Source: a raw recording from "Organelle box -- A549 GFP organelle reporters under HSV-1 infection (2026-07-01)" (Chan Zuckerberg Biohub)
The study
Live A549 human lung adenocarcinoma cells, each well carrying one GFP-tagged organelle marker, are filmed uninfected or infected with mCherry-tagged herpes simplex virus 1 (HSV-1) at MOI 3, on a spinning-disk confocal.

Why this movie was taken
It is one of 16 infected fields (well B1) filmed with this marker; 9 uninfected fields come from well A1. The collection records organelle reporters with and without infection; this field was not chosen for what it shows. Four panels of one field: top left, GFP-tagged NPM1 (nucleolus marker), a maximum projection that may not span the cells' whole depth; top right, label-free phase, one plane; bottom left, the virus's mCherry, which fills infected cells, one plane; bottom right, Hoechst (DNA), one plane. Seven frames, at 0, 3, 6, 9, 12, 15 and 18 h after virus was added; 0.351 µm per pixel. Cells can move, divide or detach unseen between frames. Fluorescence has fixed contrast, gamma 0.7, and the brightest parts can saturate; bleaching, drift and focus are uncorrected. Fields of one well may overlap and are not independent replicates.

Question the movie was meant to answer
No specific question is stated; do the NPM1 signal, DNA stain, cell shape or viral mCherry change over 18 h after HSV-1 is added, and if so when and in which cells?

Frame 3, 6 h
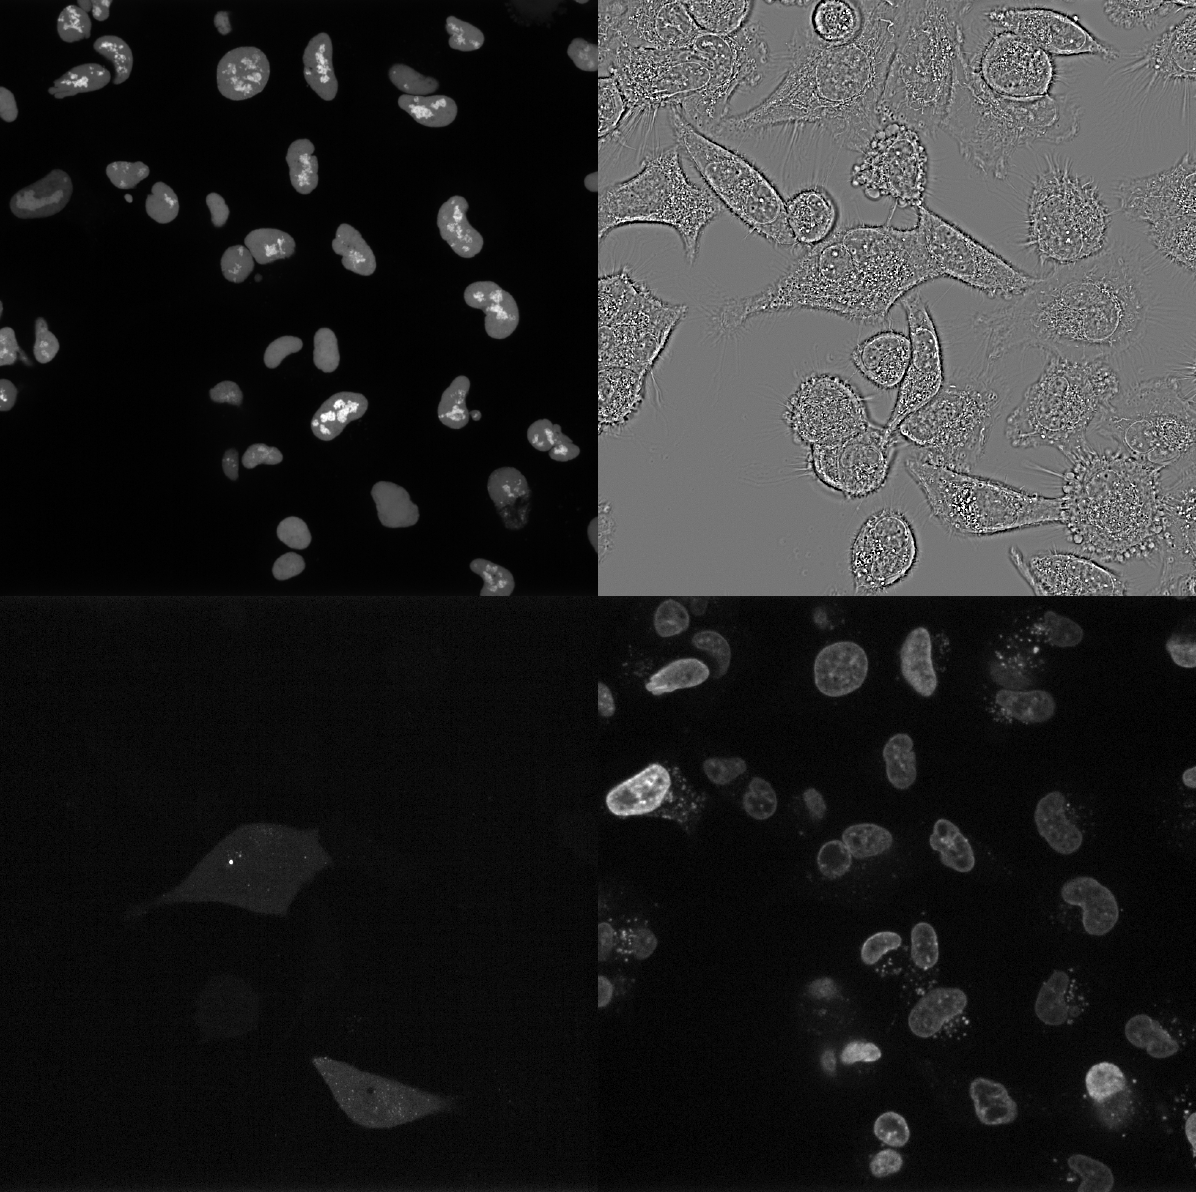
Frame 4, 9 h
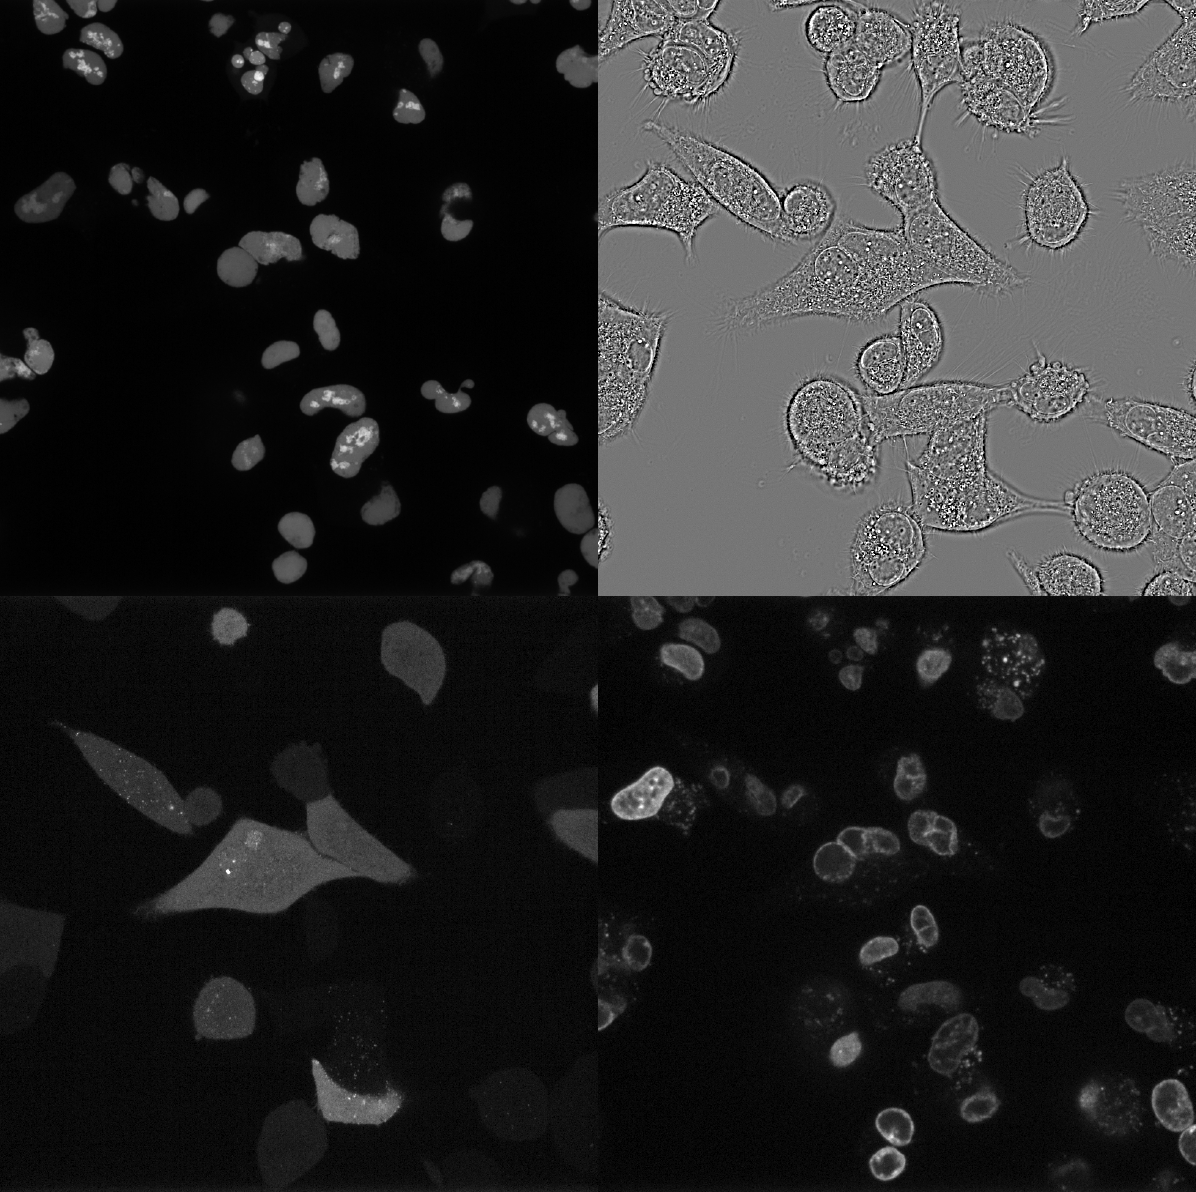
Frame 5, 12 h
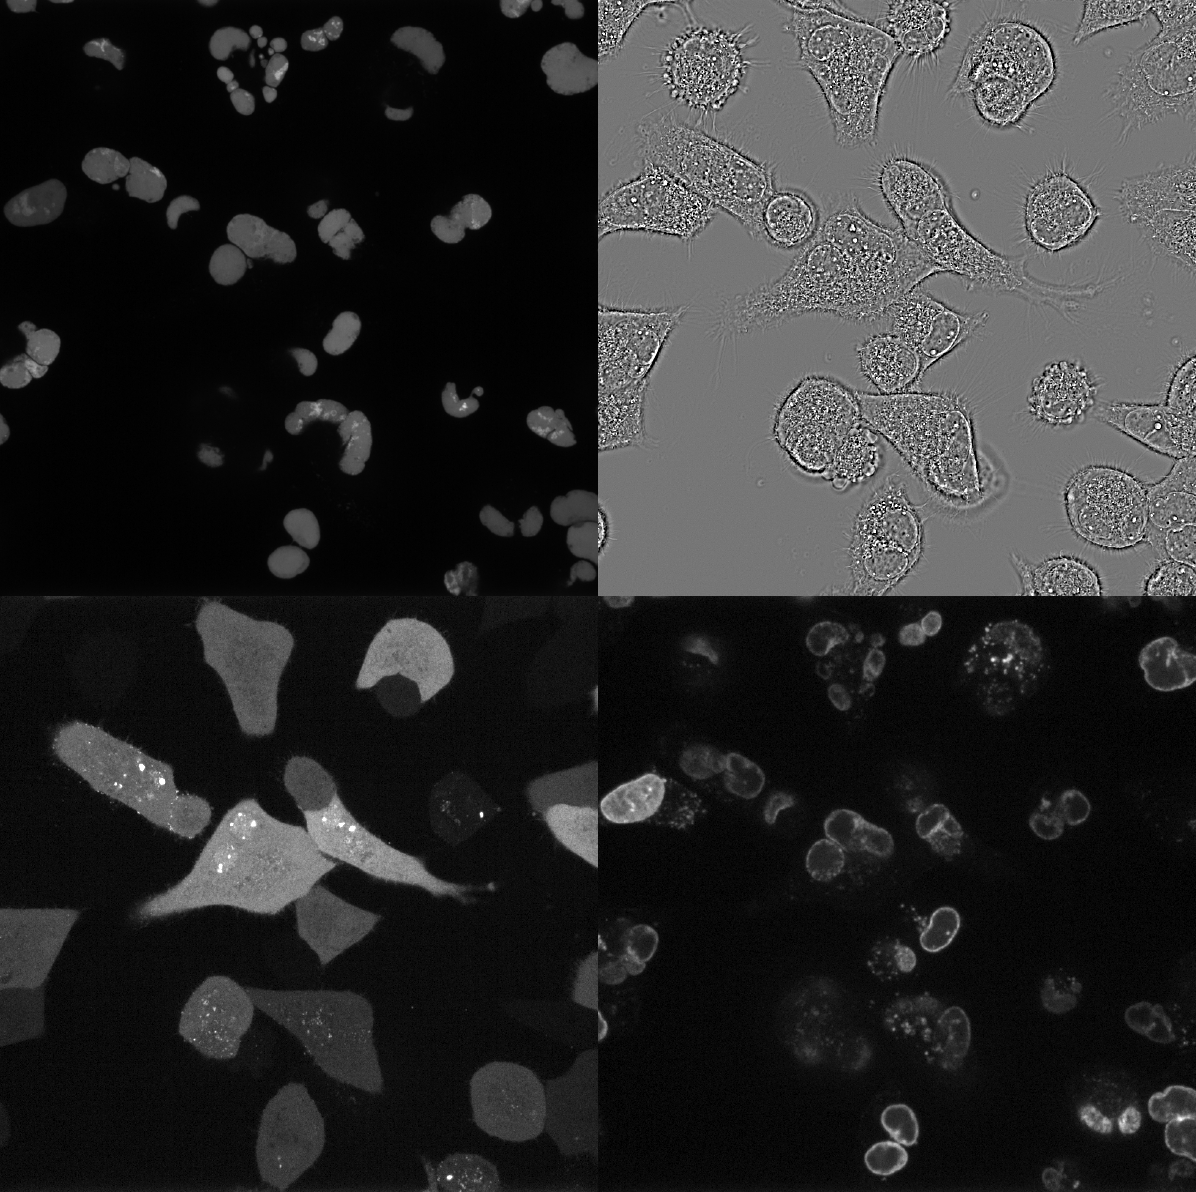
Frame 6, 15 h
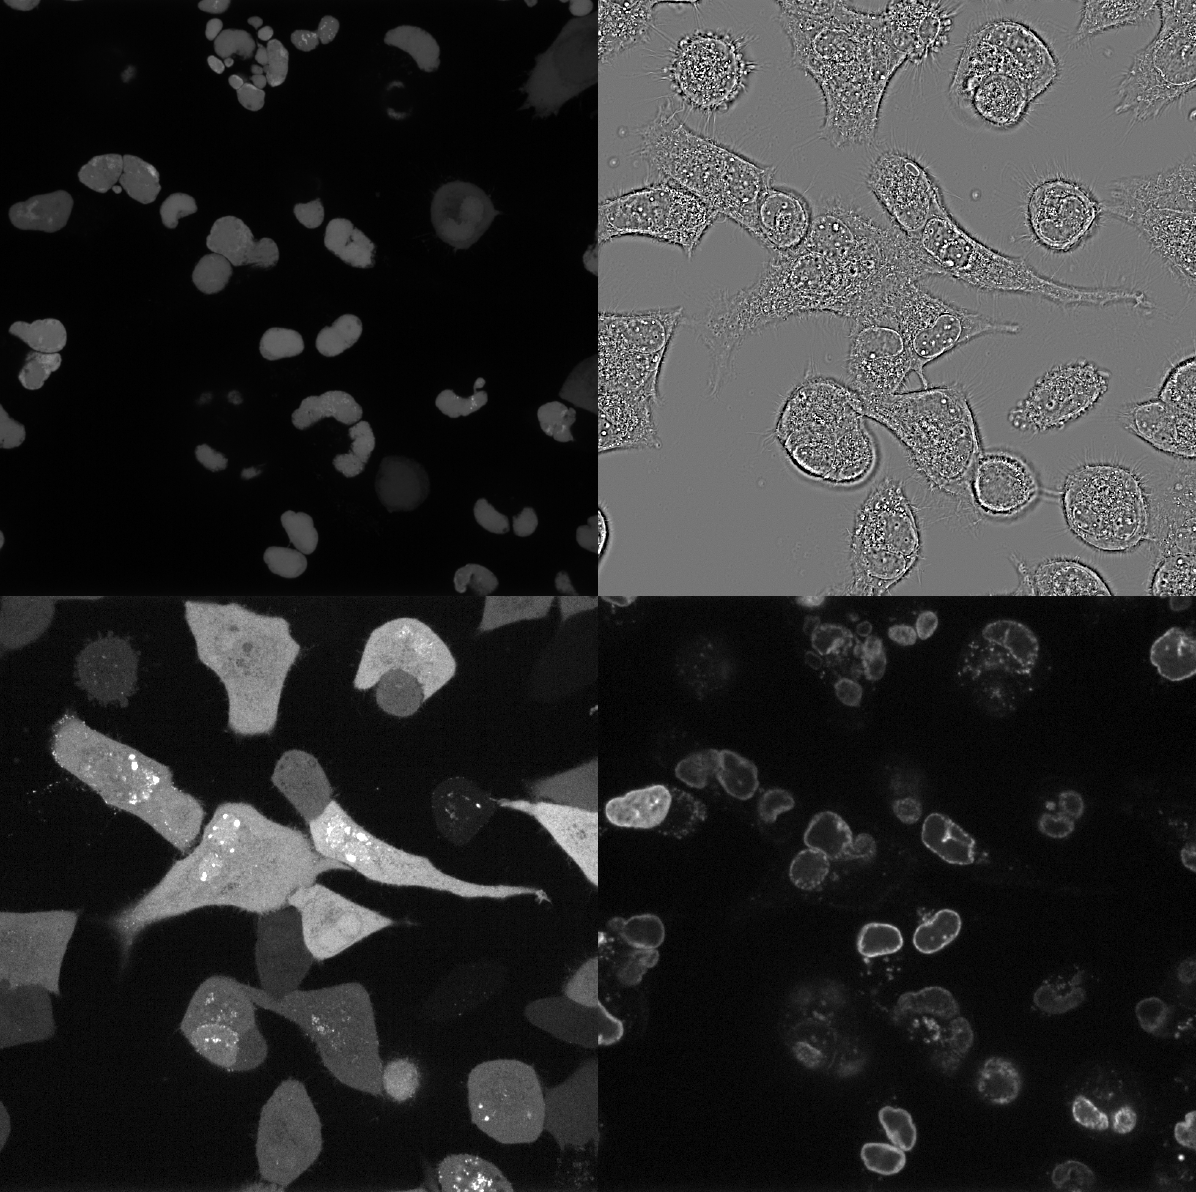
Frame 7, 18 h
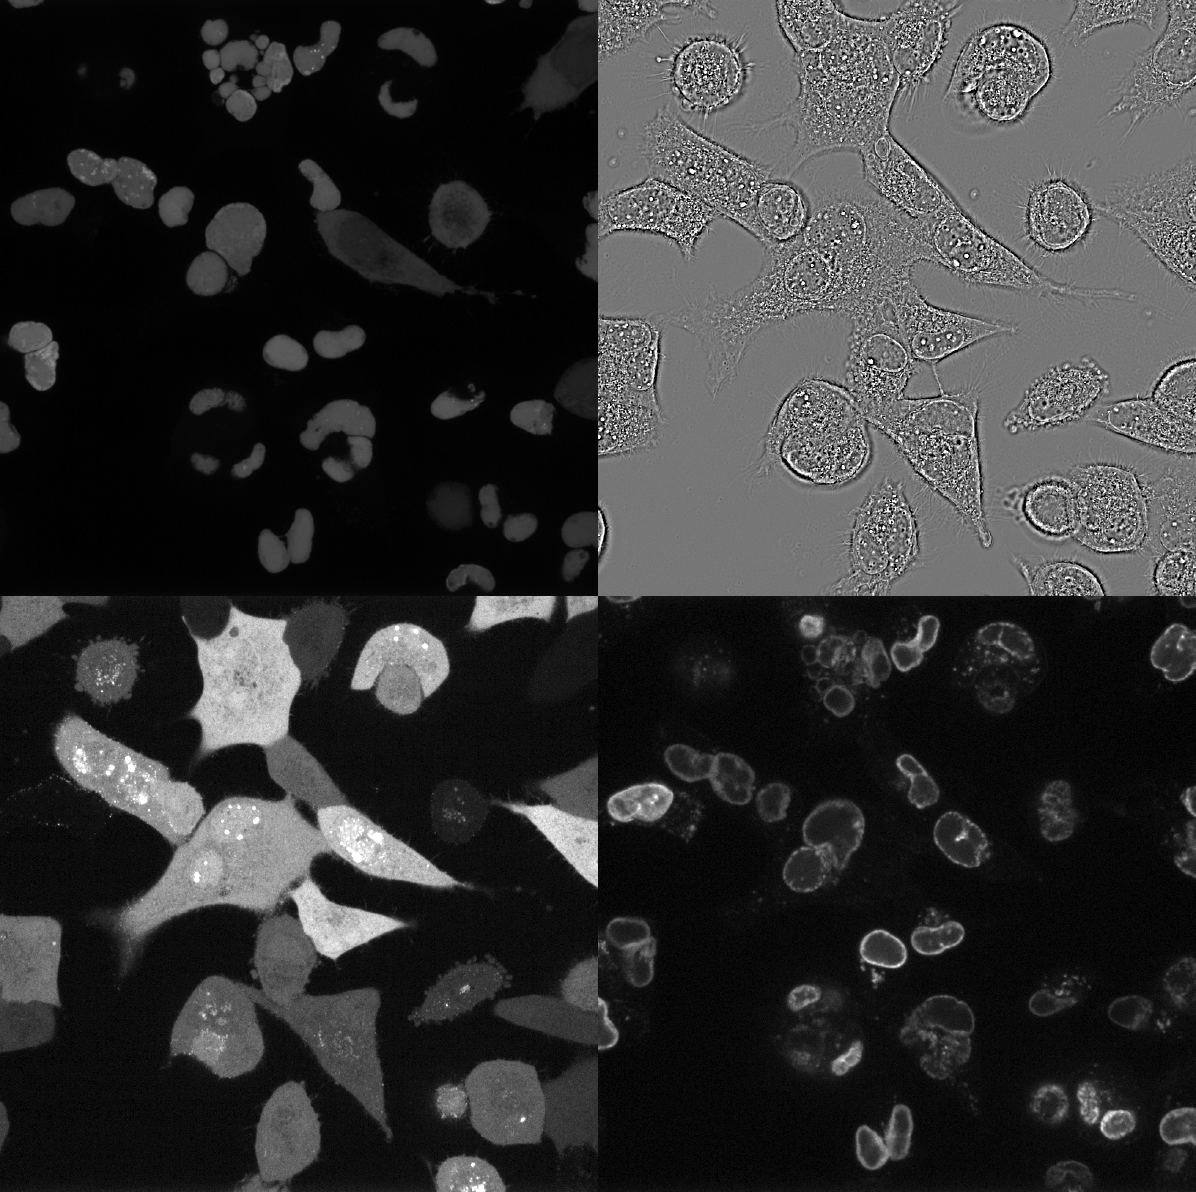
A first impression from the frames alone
Two nuclei apparently sharing one cytoplasm go through viral remodelling out of step. Frames: at 6 h one nucleus has rim-concentrated DNA and only faint NPM1 flecks while the other keeps a compact nucleolar patch, although one mCherry-filled cytoplasm surrounds both. By 18 h the upper nucleus is clearly more swollen. Inference: if this is one cell, soluble viral proteins reach both nuclei, so NPM1 dispersal and chromatin displacement may depend on a genome replicating in that nucleus rather than only on diffusible factors. That would separate a nucleus-local trigger from a UL24-type protein effect acting throughout the cell.

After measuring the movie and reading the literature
Out-of-step nuclei in a probably fused cell
Two nuclei in one herpes-infected cell change at different times, probably because two cells infected at different times merged a few hours earlier, so the lag does not show that each nucleus needs its own viral genome to change.

Not tested first: there is no membrane marker, no viral genome or ICP8 label, no raw z-stack and no frame between 3 and 6 h. Fusion and mechanism are therefore inferred.

The described cell is real. At 6 h two nuclei lie in one mCherry-filled cell at different stages: the lower has rim DNA (rim/core 1.60) and little nucleolar NPM1 (p99/p20 2.12), the upper no rim (1.08) and a strong patch (3.24). At 9 h NPM1 still separates them (1.20 vs 2.13), though rim/core does not (1.29 vs 1.33); by 12 h they nearly match. The laggard finally swells most, 166 to 363 µm². mCherry varies 1.18-fold along the cell, against 4.2-fold across a real border at 6 h.

The history changes the meaning. At 3 h a rounded cell with micronuclei touches the spread cell, and its faint mCherry ranks first of 525 boxes while the spread cell is at background. At 6 h it has left its place and the spread cell has an extra nucleus, a micronucleus and bright mCherry. NPM1 totals favour fusion over division; single-plane Hoechst totals favour division. I put fusion at about 70% for this cell. Projection or focus is unlikely to make the 6 h difference, since the Hoechst slice agrees with the NPM1 projection.

Counting widened the check. At 9 h, 6 of 10 multinucleate mCherry-filled cells in four fields of one well have nuclei differing at least 1.5-fold in NPM1 contrast, and 4 of 10 do not; outlines were by eye and the threshold post hoc. Only 2 cells have a followed history. The second, in B1_12, shows nuclei in separately outlined cells at 6 h, sharing one mCherry-filled cell at 9 h (1.56 vs 2.72) and converging by 18 h (1.18 vs 1.24); but that pair already differed modestly at 6 h. Two uninfected fields show no remodelling.

The reader's inference, that dispersal needs a genome replicating in that nucleus, is not tested. Cells infected at different times would lag under either model, and the laggard loses its patch within about 6 h of sharing first being seen, which also fits a diffusible factor.

The record has no paper and does not mention this. The nearest paper opened reports UL24 as sufficient to relocalise B23/NPM1; UL24 mutants form syncytia. What is left as new is nucleus-by-nucleus lag and catch-up in two followed cells, not found in print in a limited open-access search.

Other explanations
1. Nucleus-local trigger (the reader's reading). About 20% as a contributor, not exclusive of fusion. For: lag persists at least one frame in shared cytoplasm; 6 of 10 multinucleate cells discordant; b clears one lobe first. Against: unequal starting times give the same picture; nuclei converge by 12-18 h in both followed cells; no genome marker.

2. Shared diffusible factor (UL24-like) with delay for synthesis and import. Equally compatible: b lost its patch within about 6 h of the shared cytoplasm first being seen.

3. Division of A into a and b between 3 and 6 h. About 15%. For: Hoechst sum (95k to 58k). Against: summed NPM1 rises 116k to 133k while neighbours fall; unequal areas 113 and 166 µm²; R's disappearance unexplained. Whole-field nuclear counts do not decide it (34, 35, 36 at 0, 3, 6 h).

4. Two overlapping cells, or a binucleate cell with one nucleus hidden earlier. About 10%. Against: no mCherry seam at 6 h where a real border gives 4.2-fold; both outlines inside one cell in phase; one nucleus in projection at 0 and 3 h.

5. Projection or focus. Under 5% for the 6 h difference: NPM1 projection and the independent Hoechst slice agree, though a projection could merge overlapping bodies and may miss depth.

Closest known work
Nearest opened: PMC3019417, HSV-1 redistributes B23/NPM1; UL24 is involved and alone sufficient. Same: NPM1 dispersal. Differs: no scoring by nucleus in shared cytoplasm.

PMC10535440 (passages read): UL24 disperses nucleolin and B23, and UL24 mutants form syncytia. Same: both phenomena. Differs: no nuclear timing within a syncytium in passages read.

PMC5962101 (passages read): syncytial mutations, and wild-type HSV-1 fusing Vero cells by 12 hpi with salubrinal. Differs: drug, cell type, no asynchrony in passages read.

PMC5378911 (abstract only): chromatin marginalisation in HSV-1 infection. Not multinucleate.

PMC7948757 (passages read): live HSV-1 timestamp reporter; no hits for syncytium or binucleate cells. PMC6546242 (searched, no match); PMC13556964 (searched, no relevant hit).

What is left as new: live, nucleus-by-nucleus NPM1 and Hoechst lag and catch-up after apparent joining of two infected cells, in 2 followed cells. Searches found no report; titles and abstracts of open papers only.

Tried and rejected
Division of A: disfavoured by NPM1, favoured by Hoechst. Other fates for R: joining the left-edge cell (no mCherry there at 6 h, its nuclei accounted for) or being the rounded cell at (226,393) (better explained by two cells already there at 3 h); neither strictly excluded. Hoechst brightness as a lineage tag (A 86, R 31 at 0 h; b 29, a 20 at 6 h): right direction, not decisive. Concordant contrast: a pair in the main movie present since 0 h loses NPM1 contrast together by 3 h (1.43, 1.34), but its Hoechst rim/core then differs (1.29 vs 1.03 at 6 h; 1.89 vs 3.47 at 9 h), so it is not fully synchronous. B1_7 multinucleate cell: automatic scoring failed; small discs give Hoechst CV 0.42-0.59 in four chained nuclei against 0.22 in the large dim one at 9 h, still 0.30 against 0.34-0.59 at 12 h; mCherry there has a 2.25-fold gradual gradient. Suggestive only. Nuclear counts in B1_3 fall from 27 to 15 at 9 h and recover to 26, so focus or depth affects that field.

